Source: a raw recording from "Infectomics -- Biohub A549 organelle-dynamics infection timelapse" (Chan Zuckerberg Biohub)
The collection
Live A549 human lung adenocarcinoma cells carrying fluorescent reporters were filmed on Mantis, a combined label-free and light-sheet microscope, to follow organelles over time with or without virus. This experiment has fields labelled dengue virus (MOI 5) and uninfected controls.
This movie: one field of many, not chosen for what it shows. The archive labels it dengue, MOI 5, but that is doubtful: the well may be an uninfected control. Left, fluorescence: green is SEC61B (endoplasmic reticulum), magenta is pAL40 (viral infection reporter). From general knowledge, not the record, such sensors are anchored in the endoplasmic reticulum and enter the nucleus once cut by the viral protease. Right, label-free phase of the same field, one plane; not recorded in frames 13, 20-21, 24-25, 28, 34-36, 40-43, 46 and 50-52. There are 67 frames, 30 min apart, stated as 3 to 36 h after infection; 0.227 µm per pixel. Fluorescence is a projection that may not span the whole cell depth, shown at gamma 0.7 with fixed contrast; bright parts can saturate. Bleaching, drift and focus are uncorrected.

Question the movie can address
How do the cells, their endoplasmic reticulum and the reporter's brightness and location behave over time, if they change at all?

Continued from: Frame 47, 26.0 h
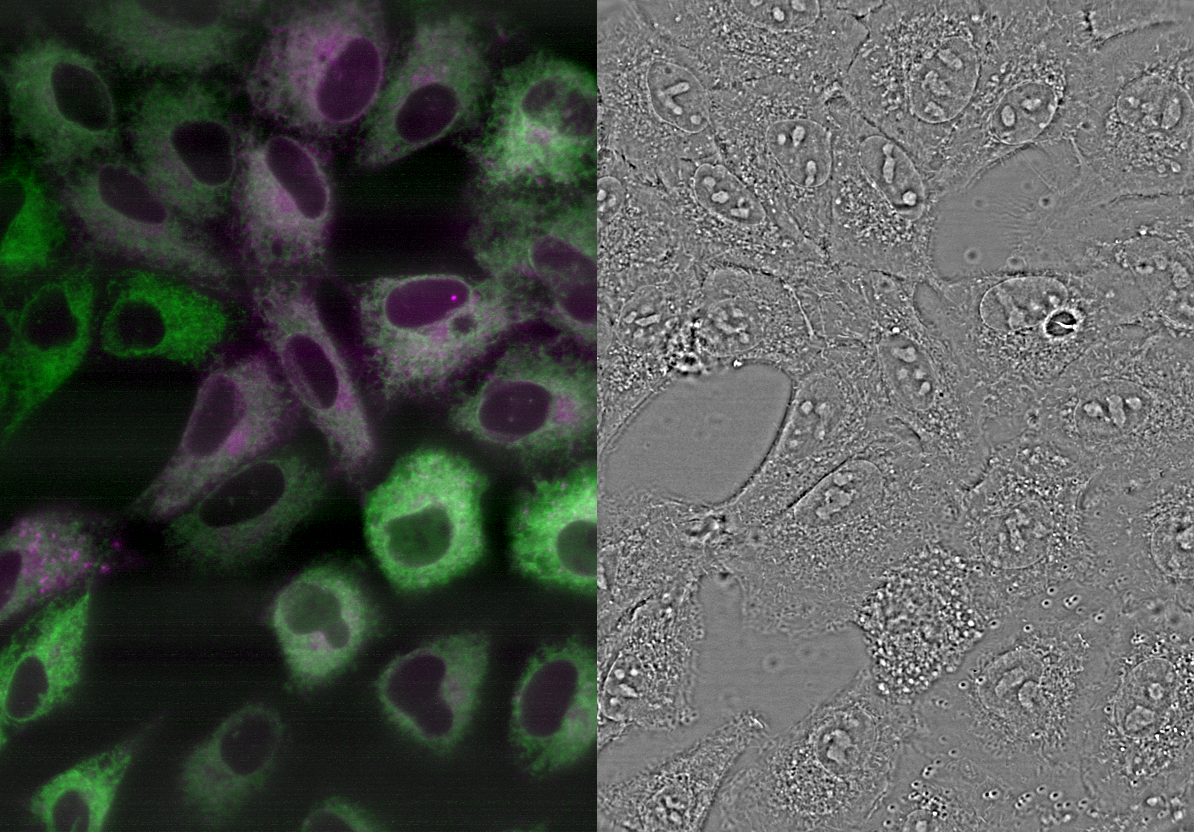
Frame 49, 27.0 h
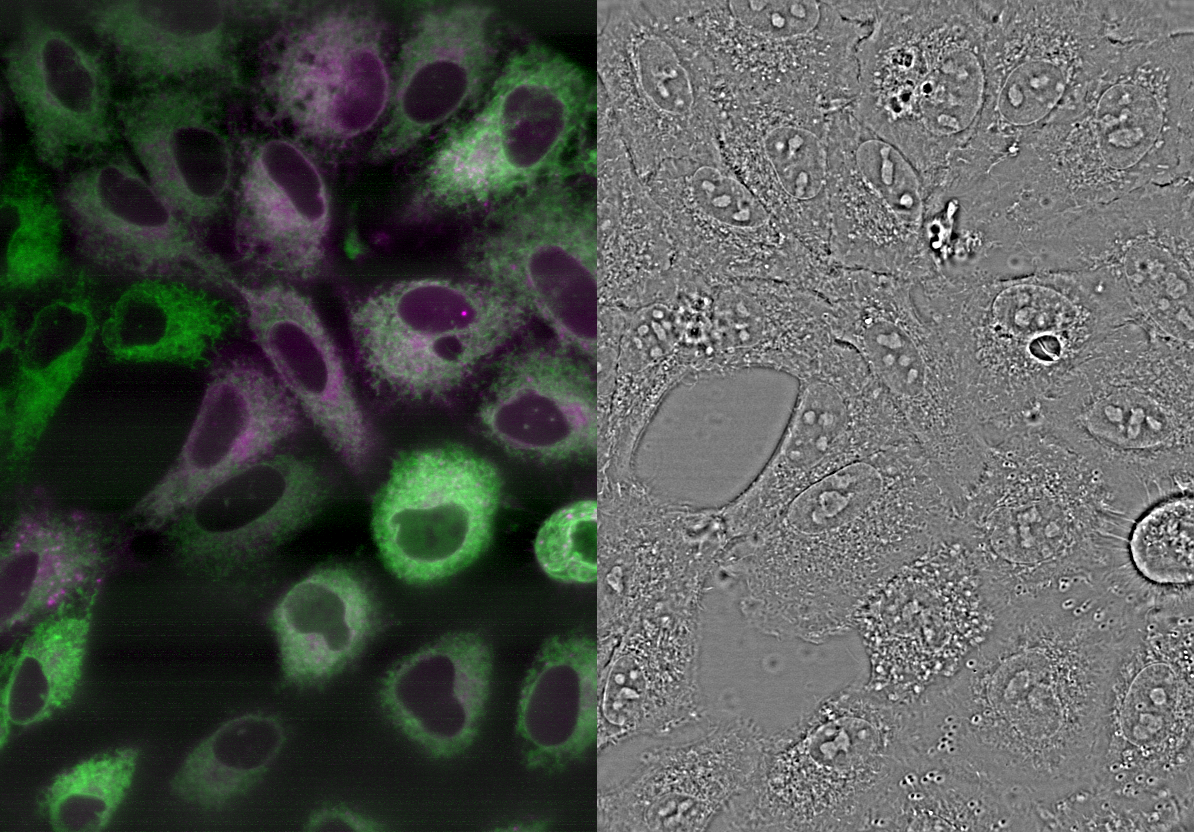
The A549 sheet closes another gap while one cell rounds up, probably for division. The SEC61B-rich cell at the right edge is still spread at 26.5 h. By 27.0 h it is a smooth ball held by retraction fibres, with ER packed around a dark core. This matches earlier mitotic entries, but the field edge cuts it and chromosomes are not resolved.

The upper-right gap narrows by 26.5 h and is covered by thin lamella at 27.0 h, probably through crawling rather than division. A refractile, partly SEC61B-positive body now lies there, probably debris from a dead cell. The pAL40-rich top cell acquires refractile bodies and ER-free holes beside a narrowed nucleus, perhaps vacuoles or engulfed debris.

The central cell withdraws its rightward extension and becomes rounder, while ER outlines its inclusion more sharply, although focus may contribute. Its nuclear pAL40 spot persists, but nucleoplasm does not brighten in any cell, so infection remains unsupported.

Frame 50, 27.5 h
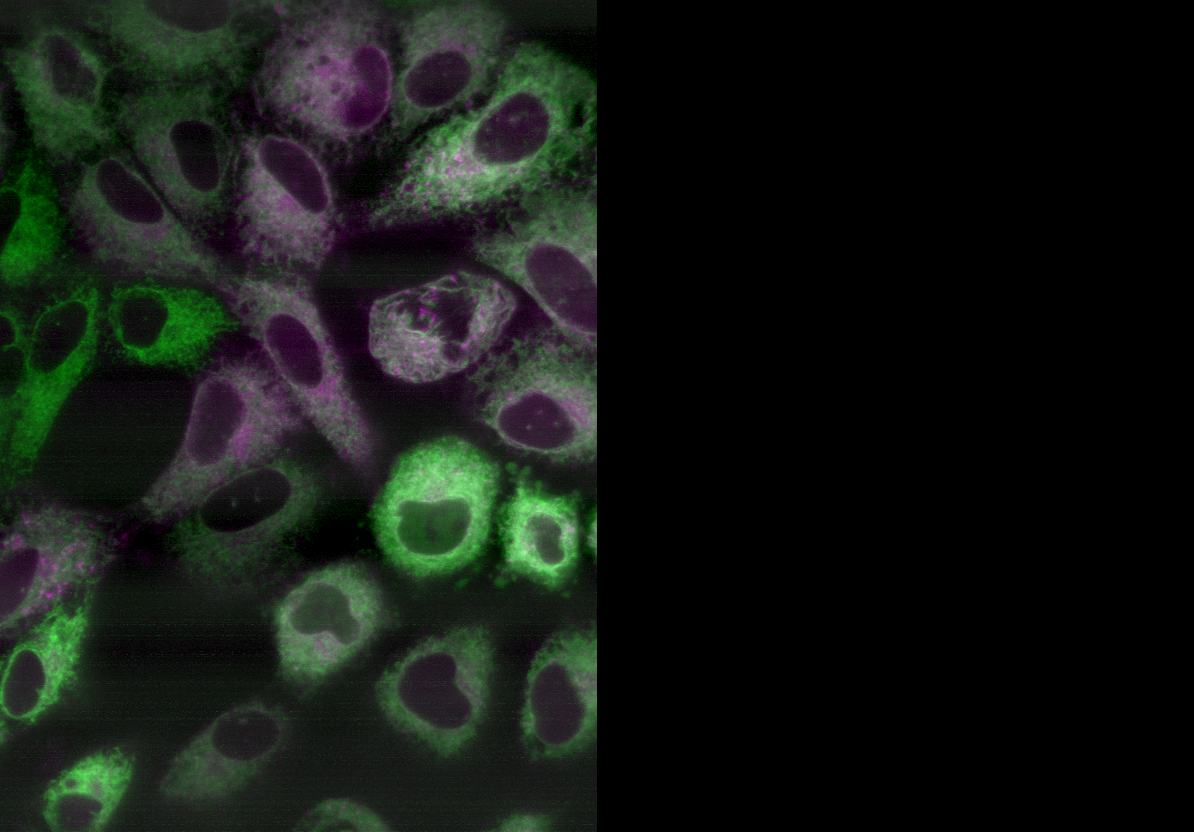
The central A549 cell is entering mitosis, about 22.5 h after it was itself born by division at 5 h, so it has completed roughly one ordinary cell cycle; the right-edge cell has probably just finished dividing. In the central cell, the smooth oval nucleus of 27.0 h has lost its outline within half an hour. SEC61B now lies in thick, curved strands around a ragged ER-free centre, probably the chromosomes, as expected after envelope breakdown. The long-lived nuclear pAL40 spot is no longer evident; pAL40-rich fragments sit among the strands, perhaps the dispersed spot or envelope remnants. A small ER-free hole suggests the inclusion is still there, so it has not blocked entry.

The rounded right-edge cell is replaced by a smaller cell with an indented, ER-bounded nucleus and SEC61B-positive blebs or fragments around it. A sliver of bright cell beside it may be its sister, supporting the division I inferred.

The upper-right cell extends ER in a point toward the newly covered gap, where the SEC61B-positive debris is gone. No interphase nucleus gains pAL40, so infection remains unsupported.

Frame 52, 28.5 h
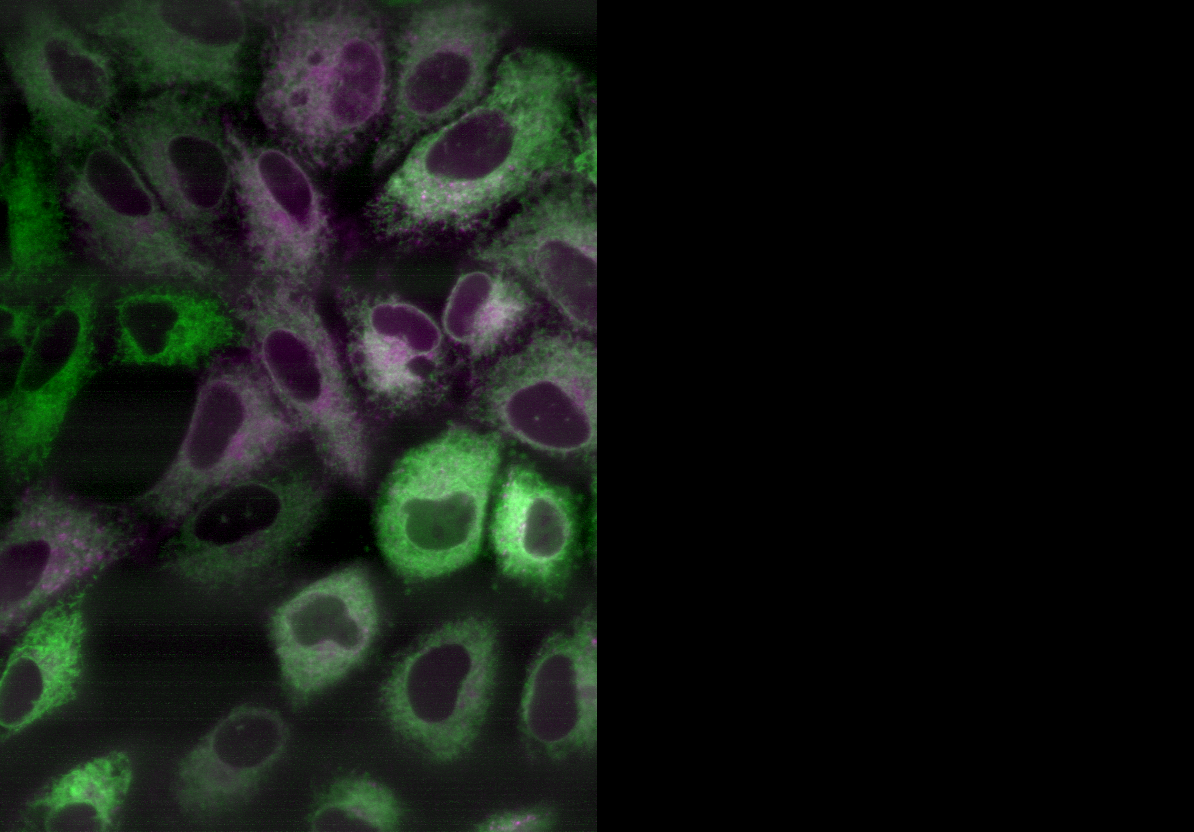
The central A549 cell completes mitosis and rebuilds both nuclei within an hour. By 28.0 h two separate daughters have ER surrounding narrow ER-free cores, probably their chromosome masses. By 28.5 h each has a broad nucleus with a continuous SEC61B rim, and ER has gathered densely on one side. Diffuse pAL40 fills both nuclei as they close, which fits re-import of soluble reporter. The old compact nuclear spot has not returned, supporting its dispersal at envelope breakdown.

The left daughter keeps a second ER-free hole from 28.0 h, now beside its indented nucleus. This is probably the inclusion inherited by one daughter, though without phase a micronucleus remains possible.

The right-edge daughter loses its surface blebs, spreads against its neighbour and rounds its nucleus, supporting recent division. The upper-right cell shifts its nucleus toward its broadening ER-rich front as it migrates. The pAL40-rich top cell's nucleus looks mottled, perhaps from folds or overlying ER, but interphase nuclei show no clear reporter gain, so infection remains unsupported.

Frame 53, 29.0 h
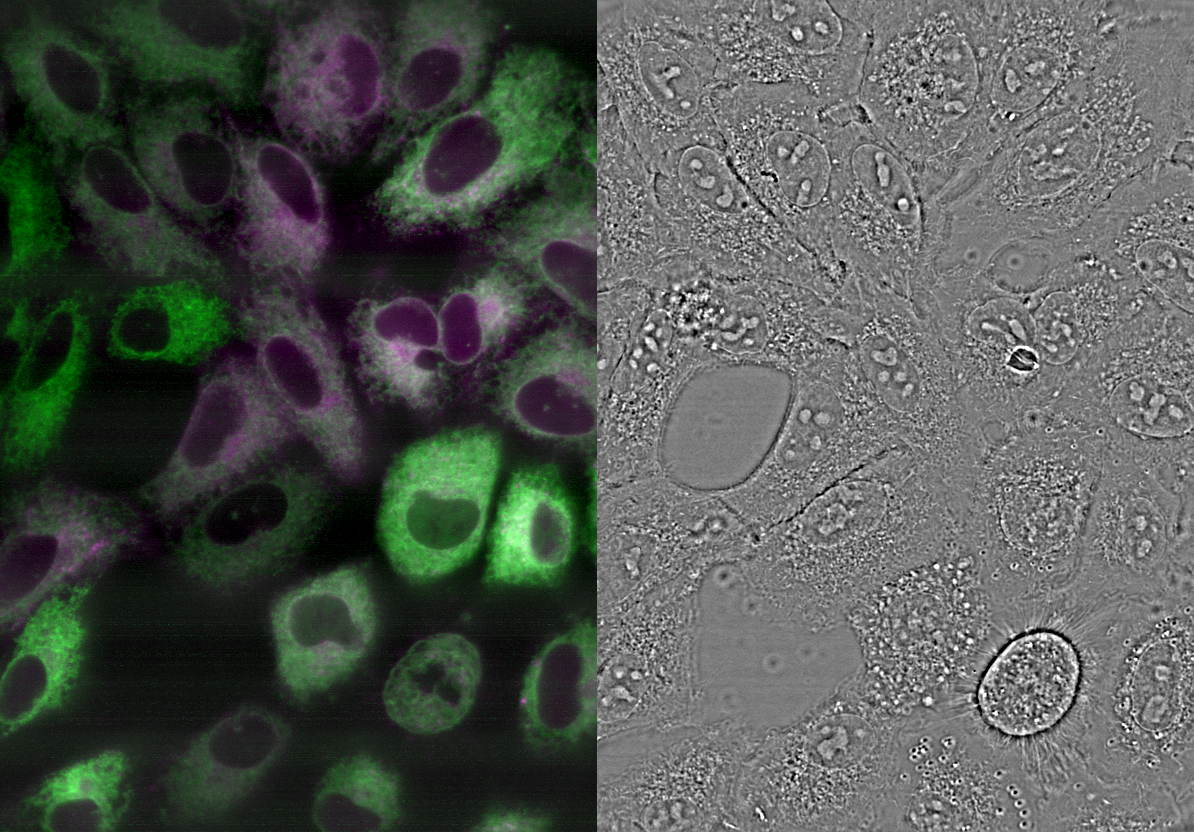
Another lower A549 cell enters mitosis within half an hour, while the central daughters keep rebuilding their nuclei. At 28.5 h the lower cell is spread, with a smooth, indented nucleus. By 29.0 h it is a ball held by many fine retraction fibres, and its nuclear outline is gone. SEC61B now forms curved strands and layers from the cortex inward around a ragged ER-free centre, probably the chromosomes. That fits envelope breakdown, with ER taking up the nuclear membrane, and its earlier nucleus showed no obvious folds at this sampling.

In the central pair, both nuclei are smooth and SEC61B-rimmed, with nucleoli in phase, and the right nucleus has moved against its sister. The left daughter's ER-free hole now coincides with a refractile body, so it is the inherited inclusion rather than the micronucleus I left open at 28.5 h.

pAL40 remains diffuse in these new nuclei, and interphase nuclei elsewhere show no clear rise, so infection remains unsupported.

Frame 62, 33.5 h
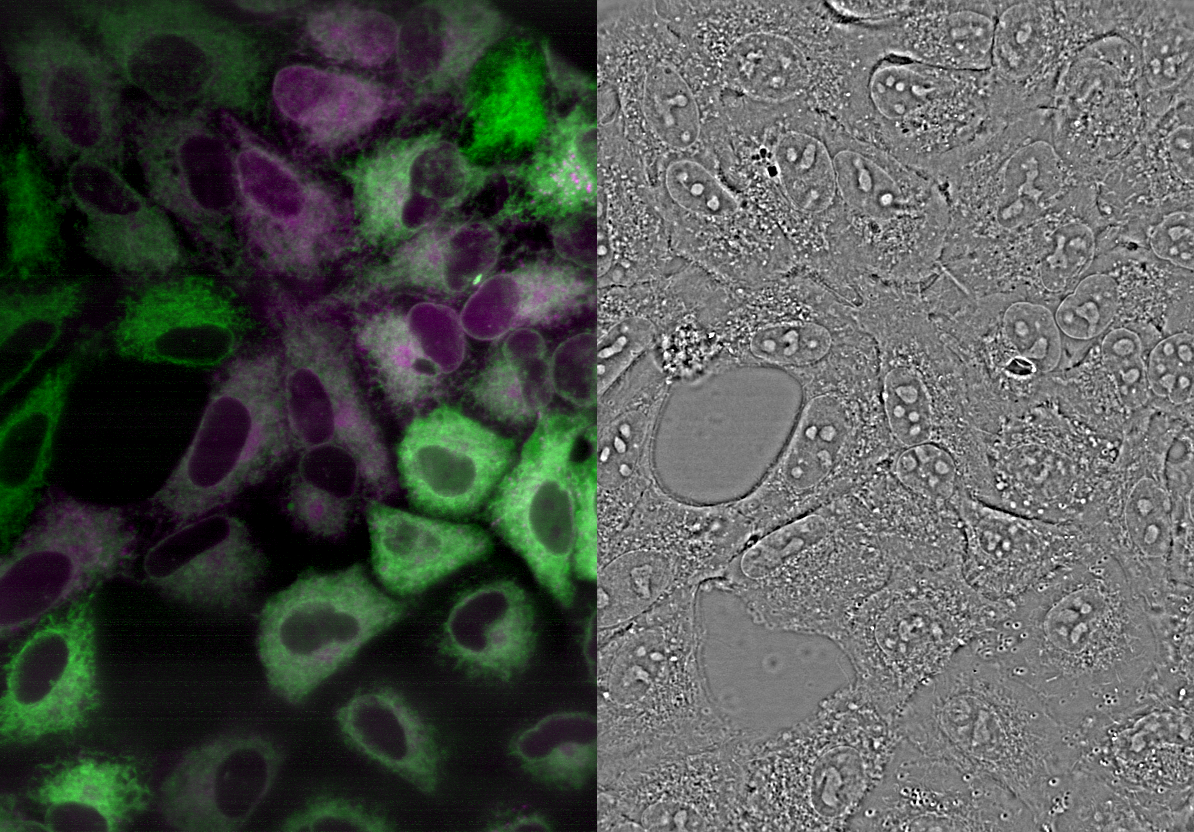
The A549 cells go through a burst of division, with at least seven mitoses in 4.5 h. The lower rounded cell is two cells by 29.5 h. The large SEC61B-rich cell above it, spread at 29.0 h, rounds at 29.5 h and is two by 30.0 h. A pale neighbour rounds at 30.0 h and splits by 30.5 h. The pAL40-rich top cell rounds at 30.5 h, as the upper-right cell contracts into ER strands around an ER-free centre; both leave daughters by 31.0 h. A right-edge cell, round at 31.0 h, splits by 31.5 h, and a lower right-edge cell rounds at 31.5–32.0 h and is two by 32.5 h. The SEC61B-rich cell was born at 9 h and the pAL40-rich one at 8.5 h, giving cycles of 20.5–22 h, so the cluster is probably the descendants of the earlier wave dividing again.

Most new nuclei smooth by 33.5 h, though the pAL40-rich daughter re-forms a multilobed one. Daughters fill the upper-right space, joined from 30.5 h by a very SEC61B-bright cell without detectable pAL40, which cannot report infection. The two smooth-edged gaps persist, and the inclusion stays beside its daughter's nucleus.

In the upper-centre interphase cell, nuclear pAL40 modestly brightens and mottles at 33.0–33.5 h, but stays below its perinuclear level. This is the first candidate rise; focus or overlying ER could contribute, so infection remains unproven.

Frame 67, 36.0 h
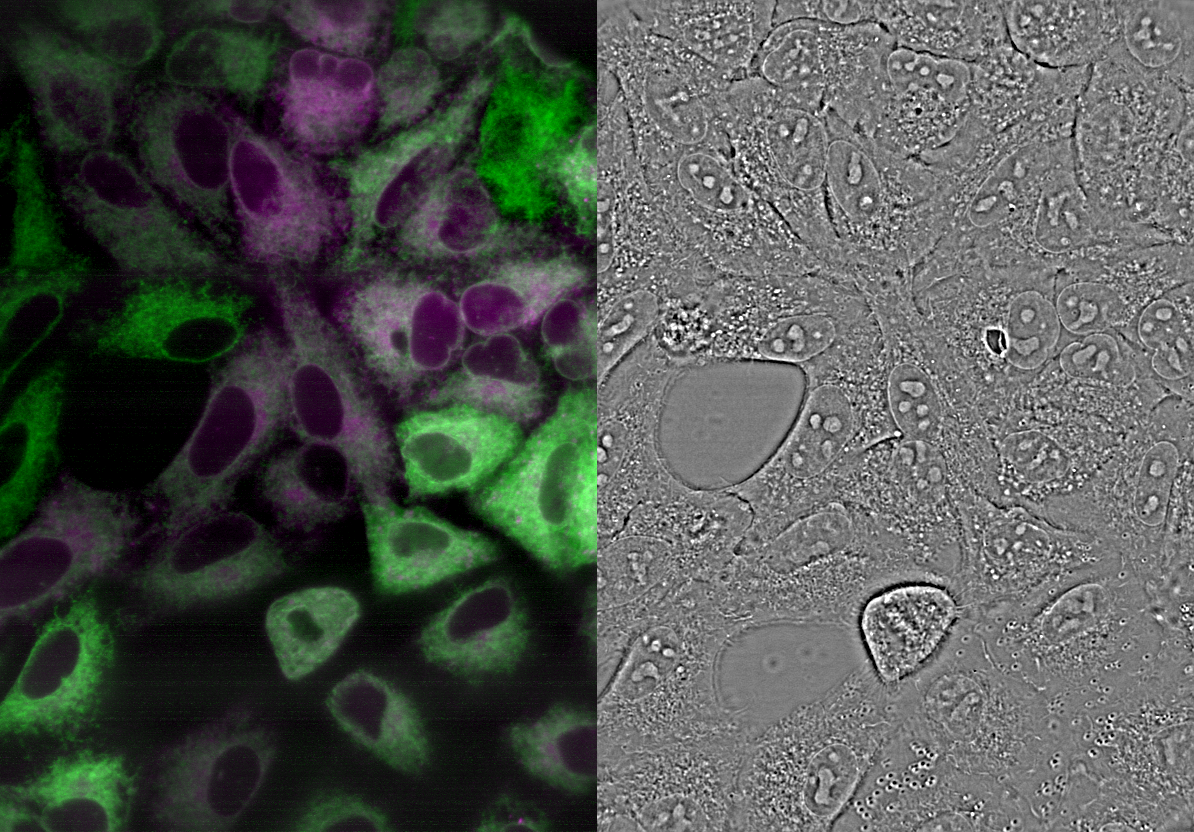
The A549 cells are still dividing as the movie ends. Two pale top cells round up at 35.0 h, with ER surrounding ER-free centres. By 36.0 h each has given way to a pair, and the left pair already has SEC61B-rimmed nuclei. The SEC61B-rich lower cell, once the small studded one, stays spread through 35.5 h, then contracts within half an hour; its smooth nuclear outline is lost and ER surrounds a ragged centre, probably chromosomes at mitotic entry. Born at 9 h, it cycles in about 27 h, so long-lasting blebs and a lobed nucleus did not stop it.

The lower gap loses its upper end by 35.0 h, probably to spreading neighbours, while the larger gap largely persists. The pAL40-rich top nucleus shows several lobes beside refractile bodies, as it did after division, perhaps indented by vacuoles.

The upper-centre candidate nucleus loses its mottling by 34.5 h, returns close to its earlier pAL40 level and does not divide. Its earlier change was therefore probably folds, overlying ER or focus, not cleavage. No reporter-positive nucleus gains lasting signal by 36 h and interphase ER keeps its ordinary network. In two other wells of this row labelled dengue, nuclear pAL40 outgrew the cytoplasmic signal by 10 h and exceeded it severalfold by 17.5 h, so an insensitive reporter is unlikely. The field fits uninfected cells; reporter-negative cells, or very inefficient infection, cannot be excluded.

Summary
These A549 cells grew from a loose group at 3 h into a nearly closed sheet by 36 h, through division, spreading and migration. Divisions were frequent from 3 to 10.5 h, occasional at 14.5 and 17 h, not clearly seen from 17 to 22.5 h, and frequent again from 23 h, with at least seven between 29 and 33.5 h. Four cells followed from birth to the next mitosis took 20.5, 22, 22.5 and 27 h, so the second wave is largely the first wave's descendants. In each mitosis the cell rounded up and lost its nuclear outline, while SEC61B-labelled ER surrounded an ER-free centre, probably the chromosomes. Two daughters usually appeared within about an hour, and SEC61B-rimmed nuclei re-formed over the next half-hour to an hour, probably because ER membrane re-enclosed the chromosomes. Folded or lobed new nuclei often smoothed as the daughters spread. Interphase nuclei also dented, turned and recovered during migration. Cytoplasmic pAL40 fell to less than half, mostly by 17 h, and SEC61B to about half, so bleaching probably contributes, with dilution by division or turnover also possible. One left-hand cell body was already dead-looking at 3 h; most cells stayed viable.

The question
The movie largely answers it. It shows repeated mitosis (3–10.5, 23–36 h), gap closure (27 h) and ER that keeps an ordinary network in interphase, reorganising mainly during division (27.5–29 h). pAL40 varied between cells and was undetectable in some SEC61B-rich ones (left edge from 3 h; upper right from 30.5 h). Where present, it dimmed and showed no sustained nuclear rise: nuclei stayed at roughly half to equal their perinuclear level. Nuclear signal after division (9.5, 28.5 h) fits re-import, and the one interphase candidate (33–33.5 h) faded by 34.5 h. In two other wells of the same row labelled dengue, most measured nuclei exceeded twice the perinuclear level by 10 h and reached about eight times by 17.5 h, while a field labelled control showed no such rise. A comparable sensor enters nuclei from about 8 h (PMC9640912). The reporter therefore works, and the reporter-positive cells here behave as uninfected, despite the label. Infection of reporter-negative cells, or a very inefficient one, cannot be excluded.

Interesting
1. One cell's refractile inclusion, first seen at 7 h, indented its nucleus (17–21 h), which recovered when it moved (22.5 h). The cell still divided on a 22.5 h cycle, and one daughter inherited the inclusion (28.5–36 h). It may be a vacuole or engulfed material; I am confident about the indentation, not its identity. Lysosomal, lipid and membrane dyes, with 3D imaging, would test this.

2. Several SEC61B-rich cells were covered in small surface projections (13.5–21 h) yet kept intact nuclei; some later smoothed and spread (18.5, 22.5 h), and two went on to mitosis (29.5, 36 h). This suggests reversible blebbing, perhaps from weak membrane–cortex attachment or reporter stress; reversibility is fairly secure, the cause is not. Actin and ezrin imaging, myosin inhibition and cells without SEC61B overexpression would help.

3. Diffuse pAL40 filled nuclei as they re-formed (9.5, 28.5 h), in the central cell only to its level before mitosis, suggesting a soluble pool. It is far weaker than the nuclear filling in the dengue-labelled wells, so a nucleus-to-cytoplasm ratio separates the two better than nuclear brightness. My confidence is moderate about the pool. Uncleavable reporter, protease inhibition, immunoblotting and a viral antigen stain of this well would test both it and the label.

